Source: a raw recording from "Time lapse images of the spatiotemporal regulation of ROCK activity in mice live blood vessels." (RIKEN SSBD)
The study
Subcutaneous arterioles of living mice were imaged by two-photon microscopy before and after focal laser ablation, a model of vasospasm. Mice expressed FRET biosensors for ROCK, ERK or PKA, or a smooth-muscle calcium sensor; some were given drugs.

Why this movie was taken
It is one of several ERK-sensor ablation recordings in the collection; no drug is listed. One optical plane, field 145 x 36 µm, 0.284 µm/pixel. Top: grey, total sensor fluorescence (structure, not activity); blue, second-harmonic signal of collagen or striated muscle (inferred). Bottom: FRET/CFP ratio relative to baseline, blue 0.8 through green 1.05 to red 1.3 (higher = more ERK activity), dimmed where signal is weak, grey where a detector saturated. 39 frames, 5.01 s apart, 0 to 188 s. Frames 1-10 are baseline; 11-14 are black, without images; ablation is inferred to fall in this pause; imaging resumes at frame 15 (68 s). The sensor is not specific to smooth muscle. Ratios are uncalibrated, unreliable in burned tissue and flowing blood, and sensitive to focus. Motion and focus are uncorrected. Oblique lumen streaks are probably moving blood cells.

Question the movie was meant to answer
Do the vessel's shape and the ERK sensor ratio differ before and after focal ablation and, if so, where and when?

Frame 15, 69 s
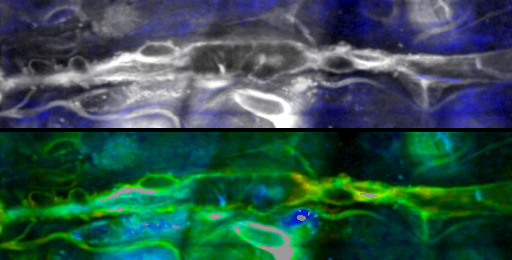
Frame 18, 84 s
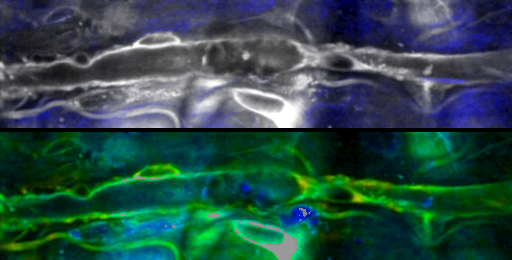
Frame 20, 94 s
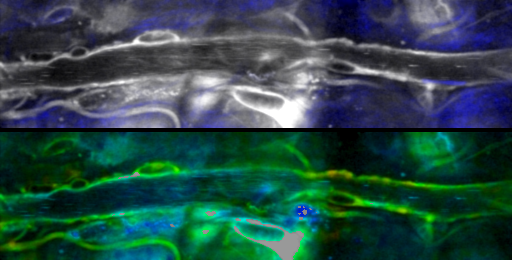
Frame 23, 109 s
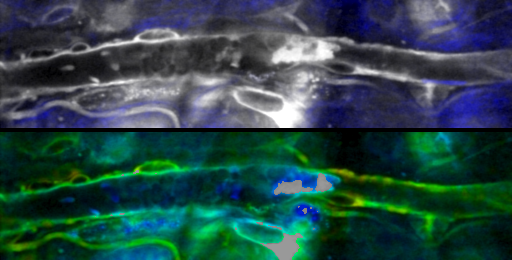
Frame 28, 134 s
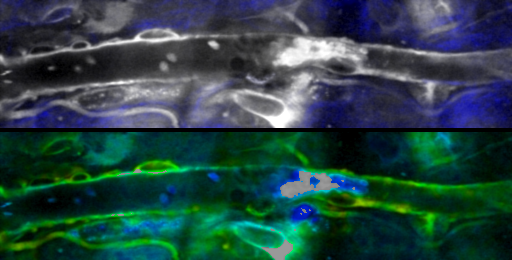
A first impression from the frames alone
The granular cell beside the wound disperses its puncta, as a degranulating mast cell might. Seen: before injury the cell is a compact cluster of bright granules with a very low ratio. After injury the cluster looks looser, discrete bright puncta lie around its edge (clearest at about 79 to 114 s), and its saturated spots dwindle until they are absent or nearly so by about 163 s. The similar granular cell farther upstream keeps its general form. Established: mast cells often lie beside skin arterioles and release mediators that act on vessel tone and permeability. Inference: local degranulation could contribute to the spasm or its relief. A heat-damaged macrophage, tissue stretch, bleaching or a focus change could look the same.

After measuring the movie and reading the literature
Granular cell is squashed, not visibly shedding granules
In one granular cell beside the laser wound in one movie, the bright specks nearby do not clearly increase or move outward after injury, some were visible beforehand, and the loss of its brightest spots also happens in a similar cell farther away, so the movie gives no good evidence that the cell released its granules.

Untestable first: one cell, in one plane of one movie, carries this claim. No marker gives its type, no z-stack shows specks above or below, the seconds around the laser shot were not imaged, and 0 of 3 other ERK movies shows by eye a comparable cell beside the wound.

The reader proposed that a granular cell under the arteriole wall scatters its granules after injury, as a degranulating mast cell would. The cell is real: before injury a flat body of about 11 x 4 um, packed with bright specks and with a very low sensor ratio; afterwards specks are plain to its right and below.

Dispersal predicts more specks, moving outward. In the box beside the cell the count falls from 9.1 per frame to 5.0-7.0, at every detection threshold tried. Five specks stay at fixed places in 20 to 25 of 25 frames. Several have counterparts before injury: 82% match in frames 15-19 against 33% by chance. Later matching is weak, 44-59% against 33-35%, and near chance in a stricter test, so carry-over is supported only early.

Some results lean the other way. In a wider window, which includes burned tissue, the count rises 7-16% for about 50 s and then falls. Specks reach 10 um from the cell at frames 23 and 25, and one brightens several-fold and later fades. A changing plane could do all this, but so could a little release; the detector recovers 139 of 315 faint injected spots and 275 of 300 brighter ones.

The cell is reshaped: its low-ratio area is unchanged just after injury (35.6 um2) while its outline rounds. Compression by the moving wall and the swollen burned structure is inferred. Its saturated spots do vanish, but the upstream comparison cell loses its own earlier, by frame 23 against about frame 33. Bleaching, dimming and focus cannot be separated, and saturation is a display threshold.

One late change is specific: in frames 36-39 the diffuse body dims by 42% while the adjacent fibre, a speck, the collagen or muscle signal and the upstream cell hold steady. That could be rupture of a damaged cell with specks left in place, unlike degranulation, or a small local tilt; three steps at the end of the file do not decide.

The record names no such cell, and the source paper was not found. The nearest paper opened reports heat- and laser-evoked degranulation in cultured mast cells (PMC4197630); autofluorescent skin macrophages (PMC9619110) are an equally open identity. The dispersal claim is not supported, and nothing in it remains as new.

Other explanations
1) Mast-cell degranulation: for, a granular perivascular cell, the transient wide-window rise, the brightening punctum, and published heat- and laser-evoked degranulation of cultured mast cells (PMC4197630). Against, no rise in the satellite box, fixed places, unchanged area just after injury, no marker. About 0.08; faint granules or release in the pause cannot be excluded.
2) Late leakage or rupture of a heat-damaged cell (macrophage, mast cell or other), specks staying: for, the body drops 42% in three frames while neighbours hold. Against, one cell, only the last frames, the ratio jump in one frame, a nearby burned structure changing shape, possible small local tilt. About 0.25; compatible with the best explanation.
3) Bleaching of granules: for, slow loss of saturation in 2 of 2 granular cells. Against, no net decline in the wound-side cell over baseline (the upstream cell's count did fall, from about 58 to 36). Not separable from focus.
4) Redisplayed puncta from neighbouring planes: for, correlation of the SHG pattern with baseline falls to 0.85-0.94. No z-stack exists to test it.

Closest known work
Nearest opened: PMC4197630 (passages), a review in which heat and red laser light degranulate the HMC-1 mast-cell line, with TRPV channels proposed. Same: laser or heat acting on mast cells. Differs: cultured cells, no ablation beside an arteriole. Nothing of the dispersal claim is left as new, because dispersal is not shown here.
PMC7484787 (passages): two-photon lifetime imaging separates resting from degranulated human mast cells and from macrophages. Differs: needs lifetime data.
PMC9619110 (passages): autofluorescent skin-resident macrophages in mouse and human, a possible identity. Differs: no injury imaging.
PMC7383902 (passages): review of intravital FRET biosensors; nothing on such a cell in the passages read.
Abstract only: PMC4961461, dermal perivascular macrophages; PMC8438482, mast-cell degranulation in mouse skin 24 h after ionizing irradiation.

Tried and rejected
Could not be run: identification of the cell type, a z-stack, a repeat in another movie, the unimaged pause. Fourier registration failed; the replacement correlation search, limited to 6 px, often hit its limit because tissue deforms. The first injection test (2 of 4 spots recovered) used uncontrolled contrast and was replaced by a check. The earlier comparison lacked a null for the post-to-baseline direction; a check gives 33-35%, which weakens the matching after frame 19. Processing: the images are single frames, but spatially smoothed, gamma-displayed and video-coded, which could merge or hide small specks; the ratio was read from display colours clipped at 0.8; saturation is a threshold, so a small dimming can erase grey spots. Averaged baseline frames reveal dim specks better than single post-injury frames, which favours finding baseline specks and could bias the matching; single-frame counts are like for like.

